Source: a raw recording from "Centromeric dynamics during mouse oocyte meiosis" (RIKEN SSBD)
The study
A collection of confocal time-lapses of mouse oocytes in meiosis, on SUMO, PIAS ligases, Sgo2 and PP2A at centromeres, and on centromeric cohesion.

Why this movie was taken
It belongs to a set filming tagged SUMO2 or SUMO3 in conjugatable (gg) or non-conjugatable (ga) form. Going by the folder name, this oocyte expresses SUMO2 ga, which should not attach to target proteins and so serves as a comparison for gg. Green is the tagged SUMO; magenta is not named for this set and is probably H2B-mCherry (chromosomes). It is one of two recordings from the session, probably consecutive parts; which part is not stated. Single panel, a maximum projection of 10 planes 2.7 µm apart, so depth is lost and objects can leave the imaged volume. 0.085 µm per pixel, field 30 µm; 112 frames about 6.62 min apart, 0 to 734.4 min from the start of the recording. The meiotic stage at the first frame is not recorded, and no treatment is stated. Whole-field jumps are probably the microscope re-centring. Images are smoothed, gamma 0.8, with fixed contrast per channel for this movie alone, so a weak channel may be mostly background; bleaching is uncorrected. The recording was not chosen for what it shows and may be uneventful.

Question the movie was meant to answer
Where is non-conjugatable SUMO2 relative to the chromosomes during meiosis, and does its distribution change over time?

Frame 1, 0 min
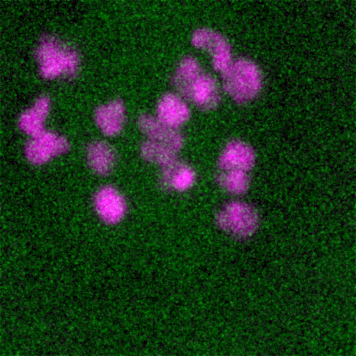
The mouse oocyte is held in the first meiotic division, where its 20 pairs of homologous chromosomes, joined by crossovers and cohesin as bivalents, must be gathered on a spindle that lacks centrosomes before the homologues are separated. SUMO is a small protein that E1, E2 and ligases such as PIAS attach to target lysines through its C-terminal di-glycine, and in other work SUMO2/3 concentrates at centromeres (PMC4616058). The ga form should lose that attachment but may still bind SUMO-interacting motifs, so this oocyte tests how much localisation depends on conjugation.

The chromosomes, marked probably by H2B-mCherry, are already condensed into separate compact bodies about 3 µm across, scattered over roughly 20 µm with no plate. About fifteen can be told apart, and several overlap in projection, so they fit bivalents. This suggests prometaphase I soon after nuclear envelope breakdown, though late prophase cannot be strictly excluded because no envelope is labelled. SUMO2 ga is weak and grainy, but once the noise is averaged it fills a rounded zone about 20 µm across around the chromosomes, about 1.4 times brighter than the cytoplasm outside. This may be the former nuclear space or an early spindle region from which organelles are excluded. The zone covers chromosomes and gaps alike, without centromeric spots or a chromosome coat, as a free pool would.

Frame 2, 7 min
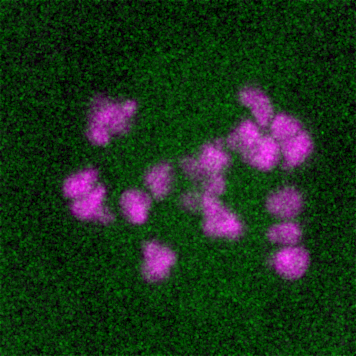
The bivalents stay condensed and unaligned while they make small, individual movements, as expected in early prometaphase I before an organised spindle holds them. The whole group shifts together by about 6 µm, probably from re-centring or oocyte drift. Once that is discounted, neighbours keep almost the same arrangement, with residual shifts of about 1 µm or less. One rounded body at the edge of the group now resolves into two lobes, which fits a bivalent rotating or two overlapping bivalents separating in projection.

The group is roughly 1.5 µm shorter along one axis but no narrower across the other, so this is not yet clear gathering and could be a tilt. In other mouse oocytes, microtubules growing near the chromosomes push and capture bivalents at this stage. Such forces are probable here, but microtubules are unlabelled.

The faint SUMO2 ga zone shifts with the chromosomes and still surrounds the whole group. It shows no centromeric spots or chromosome coat, so the protein shares the chromosomes' territory without being recruited to them.

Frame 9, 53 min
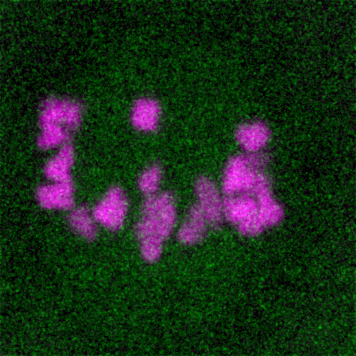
The bivalents are being rearranged by what are probably spindle forces: they leave the middle of the group and take up an open, U-shaped arc, still about 21 µm across, with no plate. A central cluster persists until about 26 min and has loosened by 33 min. At 40 min two elongated bivalents still cross the interior; by 53 min it is largely empty, with one rounded bivalent left near its open side. In other mouse oocytes, bivalents are carried to the surface of a growing microtubule ball and form a "prometaphase belt". A tilted belt would project as this arc, although the spindle is unlabelled.

Several bivalents lengthen by 40 min, one to about 5 µm long and 2 µm wide, and some remain elongated near the base of the arc. This fits homologous kinetochores being pulled apart while crossovers hold, though rotation from an end-on view could contribute. The reorganisation makes the late-prophase alternative unlikely.

SUMO2 ga still fills a rounded zone that the arc partly encloses, and by 60 min this is about 1.7 times brighter than its surroundings. The zone fits a spindle-sized ball free of organelles. The stretched bivalents and their tips, where centromeres would lie, gain no signal of their own.

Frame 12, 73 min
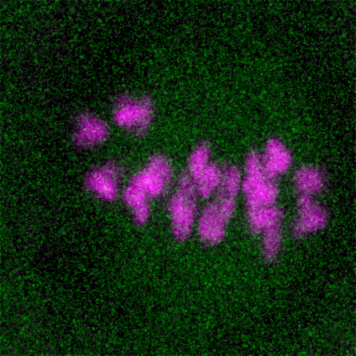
The bivalents are moving from the open arc into a broad band, and many now share one orientation, which suggests the spindle forces are becoming bipolar. By 66 min several elongated bivalents lie nearly parallel, some about 6 µm long, with their long axes across the band. This is expected if homologous kinetochores are pulled toward opposite sides while crossovers hold the pair together. In other mouse oocytes such early attachments are often unstable and need correction, so this alignment need not mean stable biorientation.

The rounded bivalent inside the arc closes its gap of about 3 µm, touches an elongated one by 66 min, and has probably joined the band by 73 min. Congression is incomplete: two bodies remain outside at one end, and the group is still about 21 µm wide. Some flattening could come from the belt tilting edge-on.

SUMO2 ga remains weak and forms no centromeric spots at the tips of the stretched bivalents. It occupies a broad, rounded territory on both sides of the band, about 1.7 times brighter than the cytoplasm beyond. This is probably the spindle region, where organelles are excluded and a free protein has more room; in other mouse oocytes, ER-like vesicles and mitochondria encircle the spindle (PMC6959240).

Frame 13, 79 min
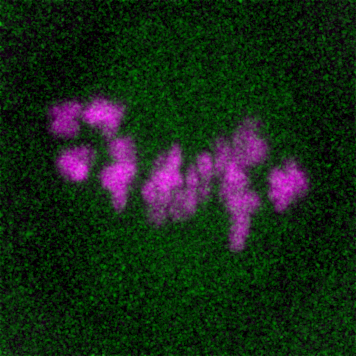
The bivalents are still being adjusted individually rather than drawn together into a plate, which fits a spindle whose attachments are unsettled. Once a common shift of about 2.5 µm is discounted, most stay within about 1 µm of their former neighbours. Of the two left outside the band, the nearer moves about 1 µm inward and now almost touches the end of a band bivalent in projection, so capture may be starting. Beside it, an oblique cluster turns more nearly parallel to the other elongated bivalents, as expected if opposing pulls are orienting homologues.

At the opposite end, a two-lobed body about 6 µm long becomes a compact one of about 4.5 µm. This could be lost tension on one bivalent, rotation, or two bivalents overlapping. The group remains about 22 µm wide.

SUMO2 ga still marks neither chromosomes nor centromeric tips. Its zone, about 1.8 times brighter than the cytoplasm around it, extends on both sides of the band and keeps pace with the shift, so it probably outlines the unlabelled spindle.

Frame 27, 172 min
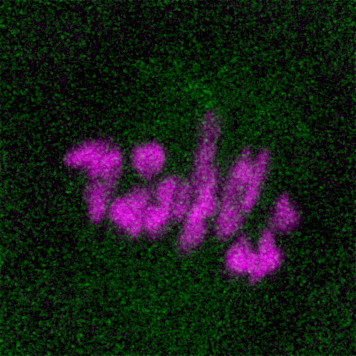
The spindle is orienting bivalents better than it is holding them in one plane. Through 139 and 159 min, slender bivalents lie side by side across the band, as expected when homologous kinetochores are pulled toward opposite poles. Yet bodies keep appearing off the band, on one side at 93 min, the other at 112 min and both at 159 min. At 172 min a rounded bivalent and a lobed group still lie on opposite sides, so any capture at 79 min brought no lasting alignment. Repeated attachment and correction is a probable cause, though individual bivalents cannot be followed reliably.

The central 12 µm strand is probably two bivalents end to end, since a separate body sat at the tip of an elongated one at 159 min. Nothing indicates anaphase.

SUMO2 ga still avoids chromosomes and centromeric tips, but its zone lengthens along the bivalents' axis. In other mouse oocytes a spherical spindle elongates into a bipolar one at this stage (PMC12457643), so the zone probably outlines the spindle. By 159 min it is about twice as bright as its surroundings. A small patch about 8-11 µm beyond one side of the band at 159 and 172 min stands above the grain, perhaps near a spindle pole.

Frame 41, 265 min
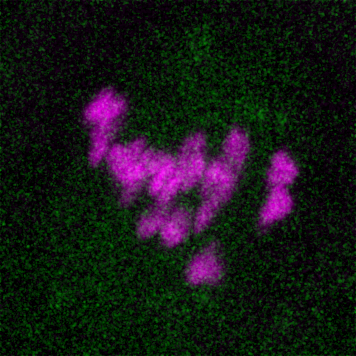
The spindle keeps pulling homologues apart within their bivalents but cannot yet hold them all at its equator. From 185 to 232 min slender, parallel bivalents are staggered along their common axis, some reaching well off the band. By 251 min the central ones have drawn into a shorter, denser band, so part of the set is congressing, yet other bodies lie off it again at 265 min.

A compact body near a two-lobed pair at the band's edge moves outward between 232 and 251 min, its distance from the pair growing from about 4 to 8-9 µm, and it stays isolated. Poleward pull on an unbalanced attachment is probable; a separated homologue is less likely but cannot be excluded. Other mouse oocytes also correct attachments for hours, so this need not mean delay. No two chromosome masses separate, so anaphase has not begun.

SUMO2 ga still marks no chromosomes or centromeric tips. Its elongated, spindle-like zone persists although the signal, inside and out, has fallen to less than half its starting level by 245 min, from bleaching, turnover or depth. Compact patches recur toward one end of the zone at two or three positions about 8-13 µm from the band, clearly above the grain. A pool at a spindle pole is therefore plausible, but no pole marker is present.

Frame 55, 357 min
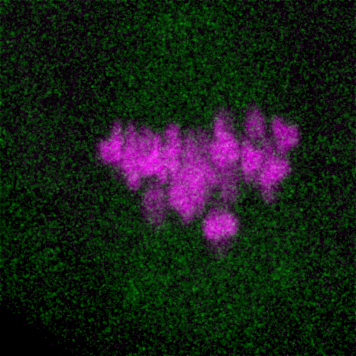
The spindle is now bringing most bivalents to its equator, so the oocyte is nearing metaphase I. At 298 min slender bivalents still lie obliquely and scattered. Between 311 and 344 min the outlying group at one end settles into a straighter band about 17 µm wide, with bivalents upright and parallel, as expected when homologous kinetochores face opposite poles.

The two lobes at the other end part to about 6 µm at 298 min, then come together and join the band by 324 min. Two neighbouring bivalents correcting attachments is likelier than separated homologues. The isolated body loses its taper and moves back, nearly touching the band by 357 min, so alignment remains incomplete. There is no anaphase.

SUMO2 ga still avoids chromosomes and centromeres, but its zone is now a barrel with the band across its middle. Compact foci lie 10-13 µm away toward both ends: one on one side and two on the other at 324 min, with the paired ones returning to nearly the same places across 318-344 min. This strengthens the case for a pole-associated pool. The haze stops at a dark corner, probably the oocyte's edge, so at least some of it is cytoplasmic signal (or autofluorescence) rather than detector background.

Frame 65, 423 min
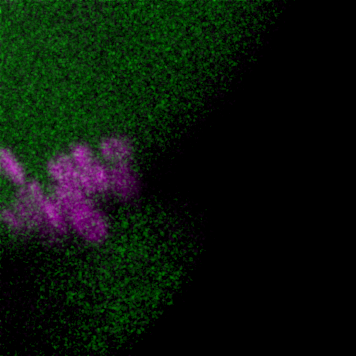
The oocyte enters anaphase I: between 410 and 417 min its homologues separate toward opposite spindle poles. From 357 to 410 min the parallel, tapered bivalents and the spindle-like zone around them swing together by roughly 60-70°, and the isolated body joins the band's edge by 390 min. The oocyte's edge also shifts, so rolling of the whole cell is as likely as spindle rotation.

At 410 min the chromosomes still form one staggered band. At 417 min about twenty short bodies lie in two broad sets roughly 8 µm apart along the spindle axis, with a clear gap in most rows and overlap or a laggard in the middle. This is expected once separase cleaves arm cohesin. Some bivalents were still staggered just before, so alignment need not have been perfect. At 423 min chromosomes sit in an indented cell margin between a large cytoplasm and a small one. This fits cortical anaphase with a cleavage furrow starting, although the field jumps and cuts the group.

SUMO2 ga does not mark the separating chromosomes or their centromeres. It fills a zone aligned with the spindle axis, about 1.5-1.7 times brighter than its surroundings. Compact foci at one end circle with the zone from 364 to 410 min, so they are probably pole-associated. The signal nearly doubles, inside and out, between 357 and 417 min, perhaps because the spindle nears the cell surface.

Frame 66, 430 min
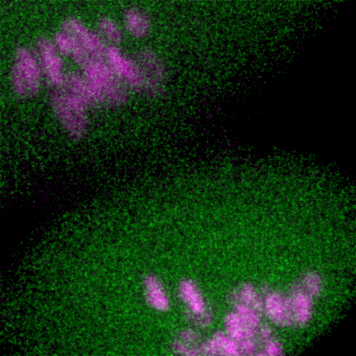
The oocyte has separated its homologues and is parting its cytoplasm into a large cell and a small one, probably the egg and its first polar body. The two chromosome groups, about 8 µm apart at 417 min, now have centres about 25 µm apart, across a dark wedge between convex cell margins. In other mouse oocytes anaphase I and polar body extrusion follow in quick succession, so this spacing fits late anaphase or telophase I. A neighbouring oocyte coming into view is unlikely, because homologue separation was already visible 13 min before. The indented margin at 423 min was then probably the early cleavage furrow, although furrow components are unlabelled. Both groups still contain scattered, separately resolved bodies, so neither set has yet compacted.

In the nearer-focus small cell, two slender chromosomes about 3 µm long lie almost parallel outside the main cluster. They may have lagged, or simply lie at the edge of a loose, tilted set.

SUMO2 ga fills both cytoplasms, more strongly in the small cell (depth could explain this), and is nearly absent between them. Neither separated set gains centromeric spots or a coat; pale chromosomes probably reflect overlapping haze.

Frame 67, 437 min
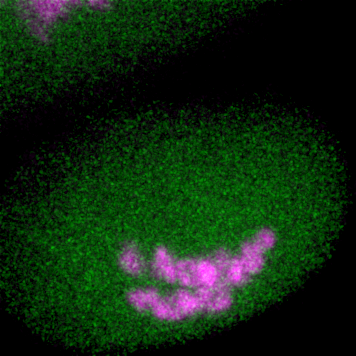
The oocyte is completing its first division: one set of homologues now sits in the small cell, best read as the first polar body. Its rounded cytoplasm is only about 29 by 21 µm, far smaller than a mouse oocyte of 70-80 µm. The margins of the two cells nearly meet at one end of the wedge, as expected beside a cleavage furrow rather than between neighbours held apart by intact zonae. Whether the cytoplasms are already fully parted cannot be seen.

After discounting the common shift, the two groups move roughly 4 µm further apart, as late anaphase elongation or movement of either cell could produce; the estimate is rough because the field edge cuts both groups. The smaller cell's chromosomes now form two arcs about 3 µm apart across 13 µm, with one body still detached. A tilted ring of separated chromosomes would look like this; split sister chromatids cannot be inferred.

SUMO2 ga fills the smaller cytoplasm diffusely, without centromeric spots or visible enrichment between the cells.

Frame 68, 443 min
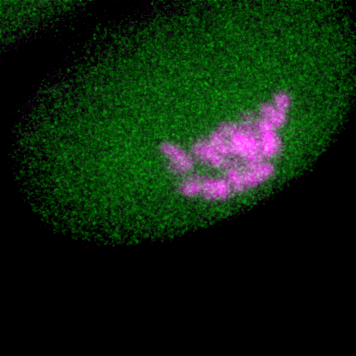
The chromosomes in the smaller cell, probably the first polar body, stay in one loose group close under the cortex while their arrangement turns. The whole field shifts about 10 µm, likely re-centring on this group. Beyond that, the chromosomes slide roughly 2 µm along the cortex, with the outer arc still about 2 µm beneath it. The two arcs remain about 3 µm apart but now meet at one end around a chromosome-poor gap, which strengthens the tilted-ring reading and weakens any idea that two sets are separating.

At the open end, a slender chromosome about 3.5 µm long has replaced the rounder detached body. This may be the same one turned on its side, or a neighbour leaving the inner arc.

The other chromosome group has left the field, so further anaphase elongation cannot be tested. SUMO2 ga stays diffuse in the cytoplasm and does not concentrate on chromosomes, at centromeric tips or inside the ring.

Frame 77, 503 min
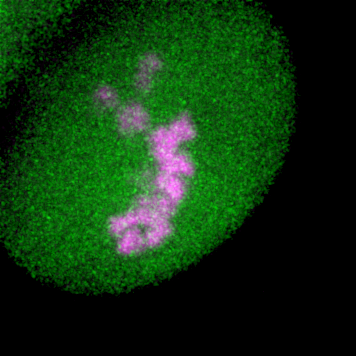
The chromosomes in the smaller cell first close into a single band, then lose cohesion as a group, which suggests a spindle that gathers them but cannot hold them. As cell and chromosomes turn together, the gap between the arcs closes by 463 min and a narrow crescent about 3 µm thick remains by 483 min. A ring turning edge-on would look like this, supporting the tilted-ring reading, though real compaction may contribute.

Chromosomes meanwhile stray. A slender one leaves one end from 463 min, and a rounded body emerges beside the crescent by 476 min and resolves into two by 503 min. The band is then jagged, with loose bodies up to 5-6 µm away. In other mouse oocytes, polar-body spindles often degenerate, a probable cause here. The chromosomes stay condensed, and there is no second division.

The crescent's middle also moves from about 2 to 6-7 µm from the cortex. SUMO2 ga brightens in both cytoplasms, from accumulation or a focus change, but remains diffuse.

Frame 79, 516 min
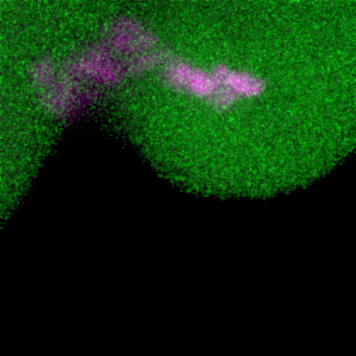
The chromosomes no longer sit compactly inside the smaller cell but stretch across the cleft toward the other cytoplasm. At 509 min the crescent becomes a staggered band about 13 µm long, while two dim bodies appear in the poorly labelled gap between the cells. They could be the strays moving outward, or members of the other group entering the imaged depth.

By 516 min, after an abrupt reorientation, only an 8 µm segment remains bright, with dimmer, blurred chromosomes continuing without a break past the apex of the cleft to span about 20 µm. A SUMO2-poor seam still runs between the two cytoplasms, even above the apex, so this does not show the furrow regressing. The small cell has probably rolled, turning part of its own set toward the cleft and out of focus. Chromosomes trapped in an incomplete furrow are a less likely alternative, since an open bridge at another depth cannot be excluded.

SUMO2 ga is brighter in both cytoplasms, probably partly from focus, yet forms no centromeric spots or chromosome coat; it is weak around the chromosomes at the cleft.

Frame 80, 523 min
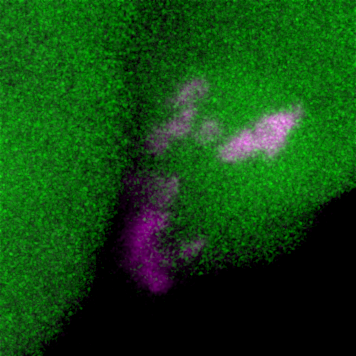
The chromosomes now form a compact subset and a scattered one. The brightest keep a dense plate about 8 µm long as it turns by roughly 40°, which may mean a spindle still holds them. At least four dimmer bodies lie outside it along the cell's cleft side, and a blurred mass about 7 µm long sits in the cleft, roughly 14 µm from the plate. Since one continuous chain joined plate and cleft at 516 min, the mass is probably part of this cell's own set, seen out of focus. Chromosomes left lagging in the division, or the other group rotating into the imaged depth, are possible alternatives.

The SUMO2-poor seam between the two cytoplasms is now plain along their whole visible border, which supports separate cells, though a bridge at another depth cannot be excluded.

SUMO2 ga follows cytoplasm rather than chromosomes: those inside the cell look pale, whereas most of the mass in the cleft carries almost no SUMO2. This supports overlapping haze over chromosome binding.

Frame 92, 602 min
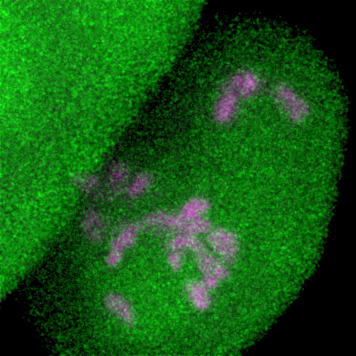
The smaller cell, probably the first polar body, is losing its single chromosome plate, and its chromosomes scatter through the cytoplasm. The plate breaks into pieces by 536 min; looser clusters then form and reopen, and by 602 min chromosomes span about 22 µm. A few strung toward one end from 562 min now form a small group roughly 13 µm from the main cluster. The split is unequal and disordered, so it does not resemble anaphase II. A failing spindle is a probable cause, as in other polar bodies, though rolling could also reveal a looser set once seen edge-on. This weakens the 523 min inference that a spindle still held the plate.

The chromosomes remain condensed, with no visible nucleus formation. At 529 min a string of bodies still links the blurred cleft mass to the plate, and by 536-543 min the mass opens into several small bodies, some of which stay along the cell's cleft side. It was therefore probably part of this cell's own set rather than a second polar body. The SUMO2-poor seam persists, favouring separate cells.

SUMO2 ga stays diffuse even around well-separated chromosomes, without coats or centromeric spots.

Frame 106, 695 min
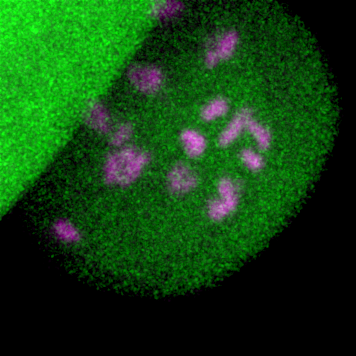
The smaller cell, still best read as the first polar body, no longer gathers its chromosomes into one array. The linked strands at 602 min loosen by 635 min into mostly separate bodies, which form an open arc roughly 9 µm across until about 662 min. This order is transient: at 681-695 min only about five bodies form a smaller cluster, and the rest are scattered over some 21 µm. The distant group no longer stands apart, so the earlier split was not a lasting segregation. Spindle failure with residual microtubule or cytoplasmic movement is probable, although rolling contributes.

An elongated group near the cleft rounds into a clump about 3.5 µm wide by 662 min. It is probably several chromosomes sticking together rather than a nucleus, since its neighbours stay condensed. A V-shaped body could be one dyad joined at its centromere, or two touching chromosomes.

SUMO2 ga dims here while brightening in the larger cytoplasm, which favours separate compartments, though depth may contribute. It still shows no centromeric spots or chromosome coat.

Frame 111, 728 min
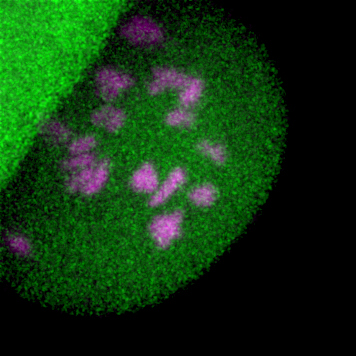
The smaller cell, probably the first polar body, keeps its chromosomes condensed but no longer moves them together, so contacts form and break locally without building a plate or two poles. The arms of the V-shaped body part steadily, from about 2.4 to nearly 5 µm between centres. Two touching chromosomes now seem likelier than one intact dyad, though separation of sister chromatids cannot be excluded. Two nearby rounded bodies meanwhile approach and overlap by 715 min, and another joins a bent chain toward the far end. Residual microtubules, cytoplasmic movement or cell rolling could drive these moves.

The clump near the cleft opens into several lobes from 701 min, supporting clustered chromosomes over a forming nucleus. The group still spans about 21 µm.

SUMO2 ga remains diffuse and much stronger in the larger cytoplasm. Chromosomes in the SUMO2-poor margin show almost none, and no centromeric spots appear, so its distribution follows cytoplasm, as expected for a non-conjugatable pool.

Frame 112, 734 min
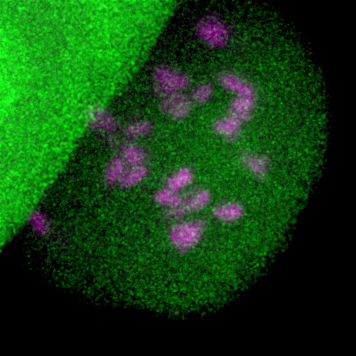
The smaller cell, probably the first polar body, ends the recording with condensed, dispersed chromosomes and no sign of a plate, segregation or nucleus. After the roughly 3.5 µm common shift is removed, its chromosomes turn together by about 10-15° while the boundary with the larger cell keeps its angle. Rolling of this cell against its neighbour is therefore likely and could explain many of the apparent contacts and separations.

The new viewing angle resolves the clump near the cleft into three elongated bodies around a small gap, further supporting clustered chromosomes. A rounded body near the centre also becomes two short lobes about 2 µm apart; rotation is likelier than fresh chromatid separation.

One chromosome looks SUMO2-positive only where it overlaps the larger cytoplasm in projection. SUMO2 ga thus never visibly concentrates on chromosomes or centromeres, as expected without conjugation, though weak binding could be missed. The larger cell's chromosomes are unseen, so its meiotic stage remains unknown.

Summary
A mouse oocyte separates homologues by gathering bivalents on an acentrosomal spindle, biorienting them, then dividing unequally to discard one set in a polar body. From 0 to 7 min the condensed bivalents lay scattered, fitting prometaphase I. They formed an arc by 40-53 min and a band of stretched, parallel bivalents by 66-73 min. For over four more hours, bivalents left and rejoined this band, probably through attachment correction, and most were aligned by 344-357 min. Anaphase I began between 410 and 417 min: at 417 min two chromosome sets lay about 8 µm apart, and by 430 min they were about 25 µm apart in separate cytoplasms. The spindle itself was unlabelled.

The smaller cell is best read as the first polar body. At 734 min it holds roughly 18-20 small bodies, compatible with one set of 20 dyads, though overlap makes the count insecure. Its chromosomes were banded at 463-483 min and plate-like at 523 min, then dispersed from 536 min without visible second division or nucleus formation. The larger cell's later meiotic stage is unknown.

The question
SUMO2 ga did not mark chromosomes or centromeres at any stage, but it was not evenly spread. From the start to 417 min it filled a zone around the chromosomes, about 1.4-2 times brighter than the surrounding cytoplasm in this display. The zone was round at first, lengthened along the bivalents' axis, and turned with them before anaphase, so it probably outlines the spindle region. After division SUMO2 ga was diffuse in both cytoplasms.

Comparison oocytes from the same session support a need for conjugation. In one SUMO2 gg and one SUMO3 gg oocyte, tagged SUMO coated the chromosomes around and after anaphase I, at about 2-3 times the level beside them. Here, and in two other SUMO2 ga oocytes, chromosomes after anaphase showed no matching pattern. Few oocytes were compared, the free ga pool is bright, and this movie follows mostly the polar body, so weak binding could be missed.

Brightness also changed. The signal fell to less than half by 245 min and rose again from about 300 min, later becoming stronger in the larger cell. Other ga and gg oocytes also dimmed and brightened, so this is not specific to conjugation; depth, bleaching and synthesis cannot be separated.

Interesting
1. SUMO2 ga shares the spindle's territory and forms compact foci near its ends, on one side from 159 min, at both ends by 324 min, and turning with the zone until 410 min. The zone may simply be free protein where ER and mitochondria are excluded; in other mouse oocytes these surround the spindle (PMC6959240). A similar zone appears in a gg oocyte, so it need not be binding. The zone is secure; pole binding is a guess. Test with tubulin and pericentrin markers, free GFP, and a SUMO mutant unable to bind interaction motifs.

2. SUMO2 ga dimmed in the smaller cell while brightening in the larger one by 695 min. Once cytoplasms separate, the oocyte may keep translating the reporter while the polar body does not. The difference is clear, its cause uncertain because depth also matters. In another ga oocyte the polar body stayed bright, then lost its signal abruptly, so its health also matters. Test with full-depth ratio imaging against an inert protein and photobleaching across the boundary.

3. Polar-body chromosomes lost their plate yet stayed condensed for over three hours. The spindle may fail while condensation persists. Dispersal is fairly secure, though rolling contributes; spindle failure is a guess. Test with tubulin, centromere markers and three-dimensional tracking, comparing uninjected and gg oocytes.

